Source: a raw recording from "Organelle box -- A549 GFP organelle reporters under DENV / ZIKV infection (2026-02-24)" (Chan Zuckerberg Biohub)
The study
Live human lung adenocarcinoma A549 cells, each well carrying one GFP-tagged organelle marker, were imaged in 3D every 6 hours on a spinning-disk confocal, either uninfected (two wells) or infected with Dengue or Zika virus.

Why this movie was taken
It is one of many fields collected to follow organelles over time with and without infection, and was not chosen for what it shows. This field is an uninfected control, well A4. Left panel: GFP-tagged ATG101, a marker for autophagosome formation sites, as the archive's maximum projection, which may not span the whole cell depth; gamma 0.7, fixed contrast, brightest parts can saturate. Right panel: label-free phase of the same field, one plane, reconstructed from brightfield. There are only 4 frames, at 0, 6, 12 and 18 h after the first frame, so cells can move, divide or detach unseen in between. Scale 0.352 µm per pixel. Bleaching, drift and focus are not corrected. The machine-predicted nucleus and membrane channels are not shown.

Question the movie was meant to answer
In cells without virus, how do the ATG101 signal and the cells' number, shape and arrangement compare across the four time points, as a reference for the infected wells?

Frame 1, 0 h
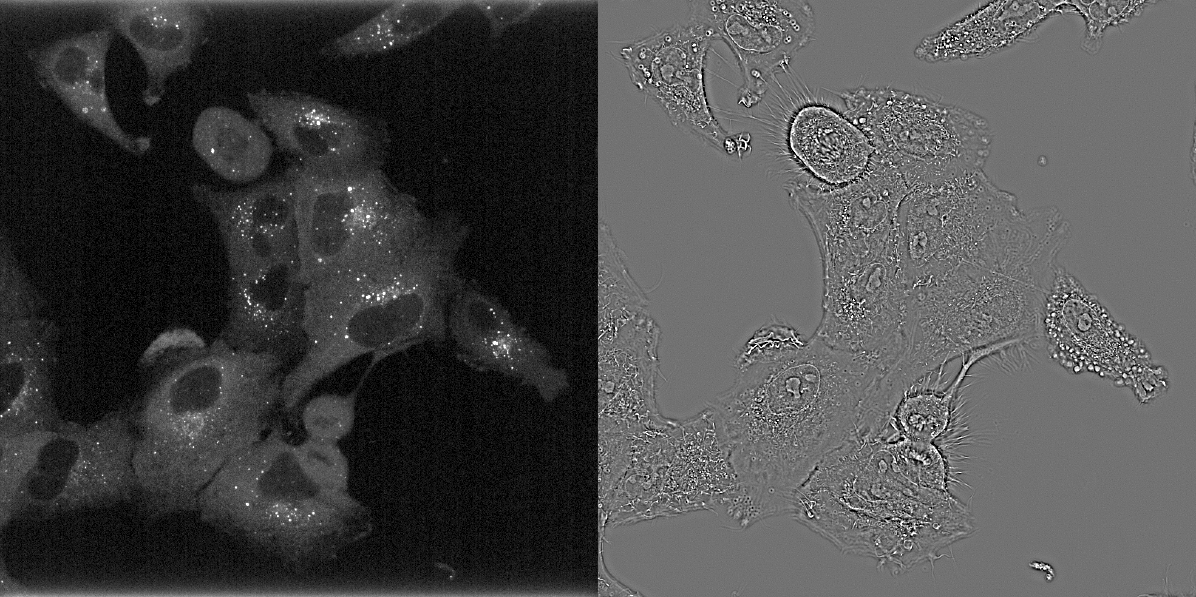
These A549 lung carcinoma cells carry GFP-ATG101, a subunit of the ULK1 complex with ULK1, ATG13 and FIP200. In other work, ATG101 binds and stabilises ATG13 [PMC3330011], and the complex gathers from the cytosol onto ER-associated sites when starvation or stress activates it, starting the membrane that becomes an autophagosome. Flaviviruses remodel the ER and engage autophagy, so these uninfected cells set the baseline.

Most of the ATG101 is a diffuse cytosolic pool that leaves the nuclei dark. Nearly every spread interphase cell also has puncta, often clustered beside the nucleus, and their number varies widely between neighbours. Some are probably initiation sites, but the tight juxtanuclear clusters could include lysosomal autofluorescence or reporter aggregates, and one time point cannot show autophagic flux.

The cells are sub-confluent: flat, adherent cells form a loose island over roughly half of the substrate, and the population is cycling. One oval cell has rounded up on retraction fibres, probably in mitosis; its centre excludes ATG101 only weakly, which fits a nuclear envelope that is opening. At the island's edge, two small cells joined by a neck, each with a dark bar that is probably condensed chromatin, look like daughters finishing division. The oval cell has about 6 detectable puncta, against about 15 to 29 in the same area of spread neighbours, and the daughters have mostly faint ones. This fits reported repression of autophagy initiation in mitosis [PMC7138195], although their thickness and a partial-depth projection could also hide puncta.

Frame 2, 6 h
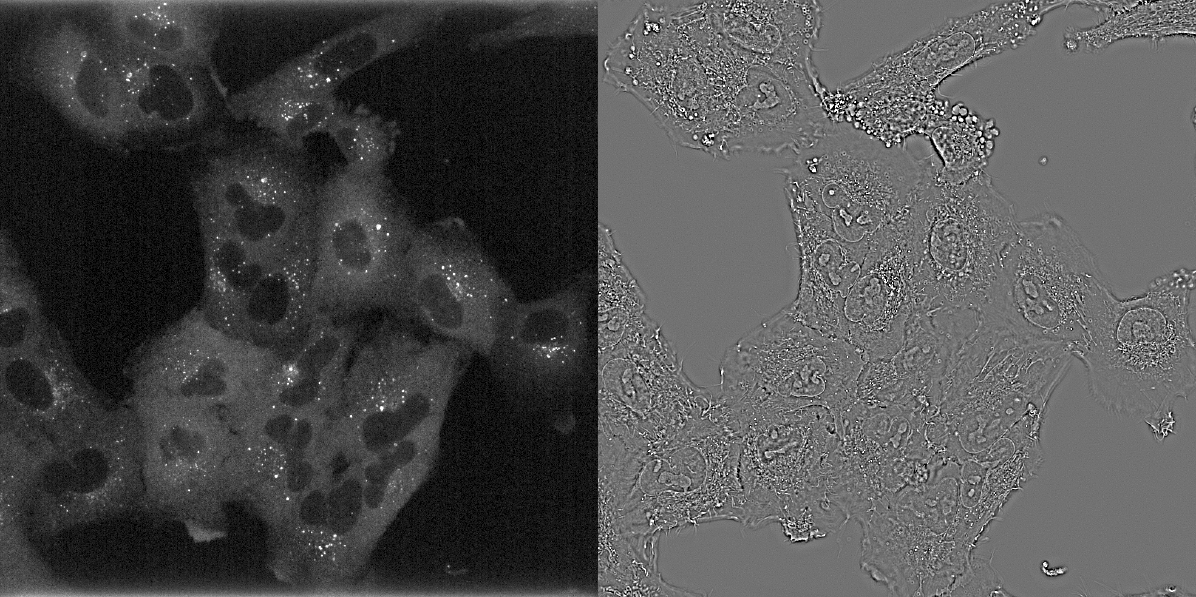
The island fills in: cells now cover about two-thirds of the substrate, up from about half, and every cell in view is spread. Neither the oval cell nor the small pair remains. They may have finished division and flattened again, but their fates fell in the unseen six hours.

The bay beside the former pair is now covered by spread cells with many more nuclear profiles than two daughters could supply. Daughters may be among them, but neighbours must also have moved in, or single nuclei must be lobed enough to look multiple. Migration is also clear at the opposite edge, where elongated cells crowded with vesicles or blebs now bridge the island to cells outside it.

Several nuclei in the filled bay are lobed or closely paired, with no clear cytoplasmic border between them. They could be abnormal nuclei or binucleate cells from failed cytokinesis, but overlapping daughters would look similar. A dumbbell-shaped nucleus was already present at the start, so such shapes are not new to these cells.

ATG101 keeps its baseline organisation: a diffuse cytosolic pool of unchanged typical brightness, dark nuclei and uneven juxtanuclear puncta. Puncta per covered area are about a tenth lower than at the start, too small a change to read as altered initiation. The newly filled area also contains puncta, compatible with their reappearance after mitosis, although these may belong to neighbours that moved in.

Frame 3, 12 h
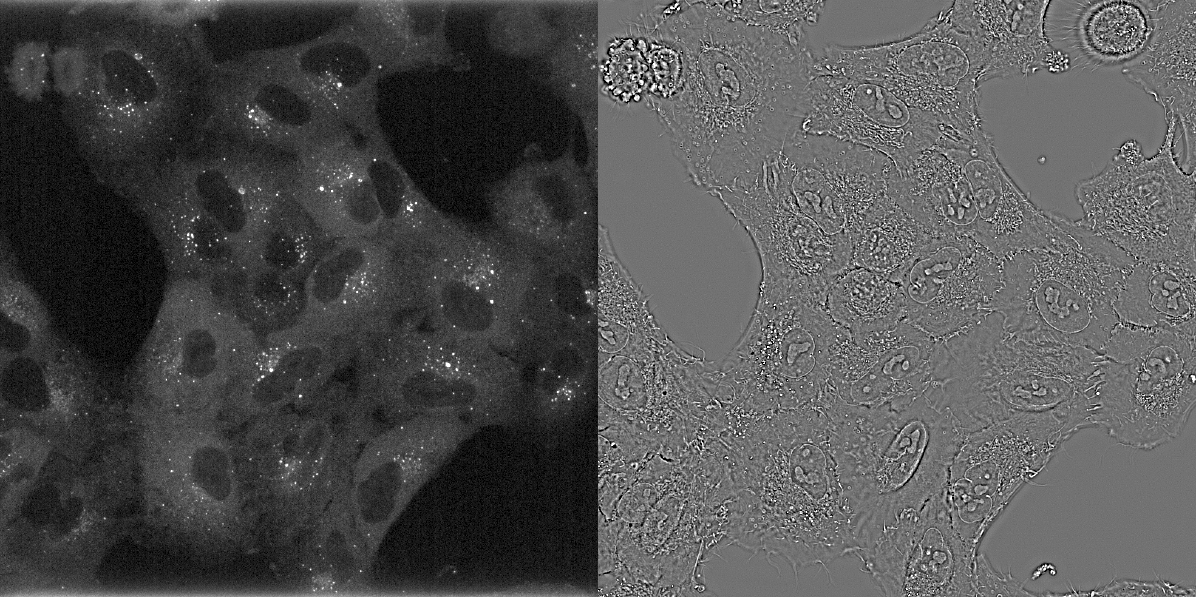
The population keeps filling its substrate, probably through both proliferation and spreading. Flat cells now cover about four-fifths of it as a broad, connected sheet enclosing smaller open areas, and new cells have appeared beside the gap next to a smooth, spherical cell. That sphere is probably in mitosis; its faint, blurred ATG101 signal cannot show whether puncta are absent, because it rises out of focus.

Two rounded, bleb-covered bodies at the edge of the sheet are most likely sisters finishing division. They are similar in size, lie face to face, keep a normal cytosolic ATG101 pool, and each has a central bar of weaker ATG101 parallel to the cleft between them, as expected of separated chromatin. Blebs at the poles are normal in anaphase in other cells [PMC8065111], though blebs this extensive leave cell death possible. These bodies carry only a few puncta, like the daughters seen at 0 h.

In the centre, two compact neighbours have similarly dim cytosol and both carry puncta. Dimness alone does not make them sisters: they belong to a patch of about five dim nuclei, with roughly two-thirds of their neighbours' cytosolic signal, where about three were seen at 0 and 6 h. That patch is probably a family of related low-expressing cells that is growing in place.

Some nuclei in the area filled by 6 h are now separate and oval, but kidney-shaped, lobed and closely paired ones persist, so failed cytokinesis is neither supported nor excluded. ATG101 remains diffuse with uneven juxtanuclear puncta and no population-wide rise. Crowding has therefore produced no obvious change in its organisation, but autophagic flux remains unmeasured.

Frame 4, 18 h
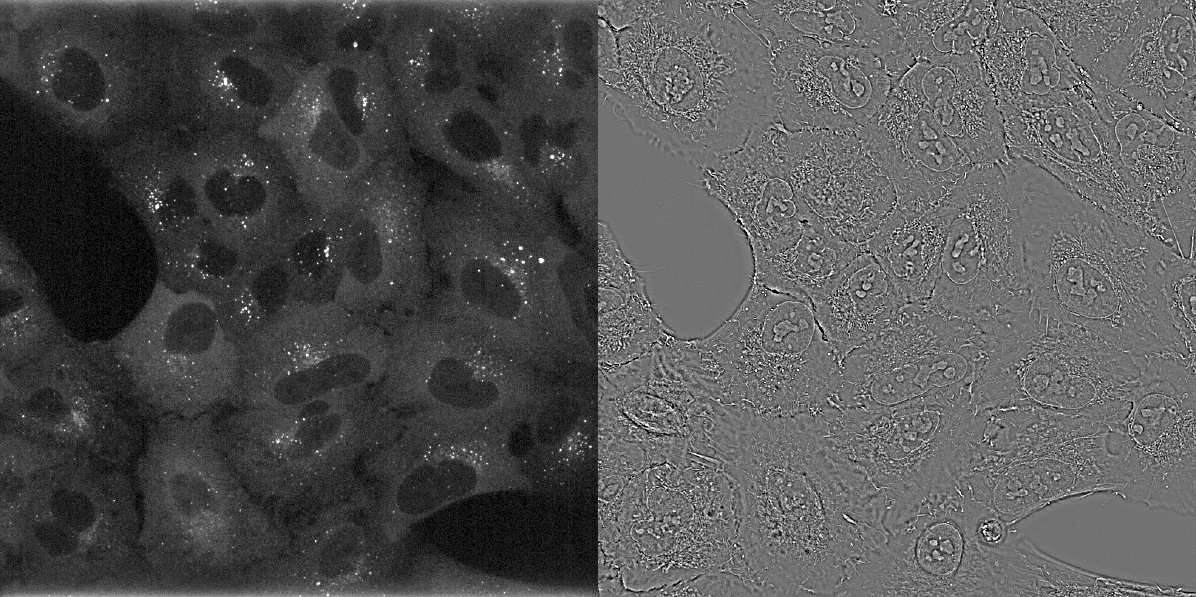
The sheet is approaching confluence, with cells over about nine-tenths of the substrate. Cells have closed the gap that lay beside the spherical cell, and the two remaining large openings have shrunk. Several nuclei now lie in or beside the former gap. Smooth, vesicle-poor lamellae span part of it, and the diffuse ATG101 signal dips there, probably because the cytoplasm is thin. Migration and spreading must have contributed.

No rounded mitotic cell is in view. The spherical cell may have divided and re-flattened, but its fate was not captured. The blebbed pair is also gone; if they were sisters leaving mitosis they have probably spread, though detachment cannot be excluded. A small round body beside one opening could be a dying cell or debris.

The dim patch in the centre still holds about five nuclei with puncta beside them, and its cytosol remains about two-thirds as bright as its neighbours'. Its two compact members appear to have spread somewhat and kept their puncta. The patch has stayed together as the sheet closed around it, which suits a local family of cells, although identities were not followed.

ATG101 remains a cytosolic pool with uneven juxtanuclear puncta, including in cells occupying the former gap. Typical cytosolic brightness has barely changed since the start, and puncta per covered area are within about a fifth of the starting value. Over 18 h, the uninfected reference is therefore increasing crowding without an obvious redistribution of ATG101; steady puncta do not establish steady autophagic flux.

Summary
ATG101 belongs to the ULK1 complex, which in other work moves from the cytosol to ER-associated sites to start autophagosomes. In these A549 cells, most GFP-ATG101 stays cytosolic, with dark nuclei and uneven, often juxtanuclear puncta. Some puncta are probably initiation sites, but lysosomal autofluorescence or reporter aggregates are not excluded.

At 0 h the cells form a loose island containing an oval, probably mitotic cell and a small pair that look like daughters. By 6 h all are gone from view, and spread cells occupy the bay beside the pair. By 12 h the cells form a connected sheet around open areas, with one probable mitotic sphere and two blebbed bodies that are most likely sisters finishing division. By 18 h the gap beside the sphere has closed and the remaining openings have shrunk. A central patch of dim-expressing cells persists throughout, from about three to about five nuclei. Division, spreading and immigration probably all contribute, but six-hour gaps hide their shares. ATG101 keeps the same organisation as the cells crowd.

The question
The movie answers partly. Cell number and arrangement are clear: by eye, nuclei roughly double, from about 17 to about 34, including cells entering the field. Cells cover about 54, 67, 82 and 92% of the substrate at the four times, and the island becomes a nearly confluent sheet. Shape shifts from isolated or elongated cells and rounded ones (0 h), through bridging cells (6 h), to mostly flat, closely apposed cells (12 and 18 h).

ATG101 retains its cytosolic pool and variable puncta in all four frames. Median diffuse brightness changes by only about 5%, so strong bleaching of that pool is unlikely. Detected puncta rise about 1.5-fold in total as cell area grows, but per covered area they stay within about a fifth of their starting value, with a small early dip. Two other uninfected fields, one from each control well, also fill in and show a similar early dip without a later sustained fall. The dip could come from spreading, focus or handling rather than autophagy, and puncta do not measure flux. Infected wells should be compared at matched times and cell densities.

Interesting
1. Rounded cells have few puncta: the oval cell at 0 h has about 6, against about 15 to 29 in equal areas of spread neighbours, and the probable sisters at 0 and 12 h have only a few clear ones. Mitosis may restrain initiation, or limited depth may hide puncta. Low to moderate confidence. Test with full stacks every few minutes, a chromatin marker, and FIP200 or WIPI2 staining.

2. Some nuclei are lobed or closely paired at every time, most conspicuously at 6 h. Other uninfected fields show them too, so they look like a standing feature of this line rather than an event at 6 h. They could reflect mitotic errors, binucleation or overlapping cells. The shapes are clear, but their cause is uncertain. Test with nuclear and membrane labels and frequent tracking through division.

3. Large, refractile vesicles or blebs crowd cells bordering open space at 0 h (an isolated cell) and 6 h (the bridging cells), but are much less prominent in the 18 h sheet. They could be lipid droplets, lamellar bodies, vacuoles or surface blebs linked to low density or stress. The other control well has a similarly bleb-rich group inside its sheet at 12 h, which weakens a simple density effect. Low confidence. Test with lipid, lysosome and membrane dyes across controlled seeding densities.

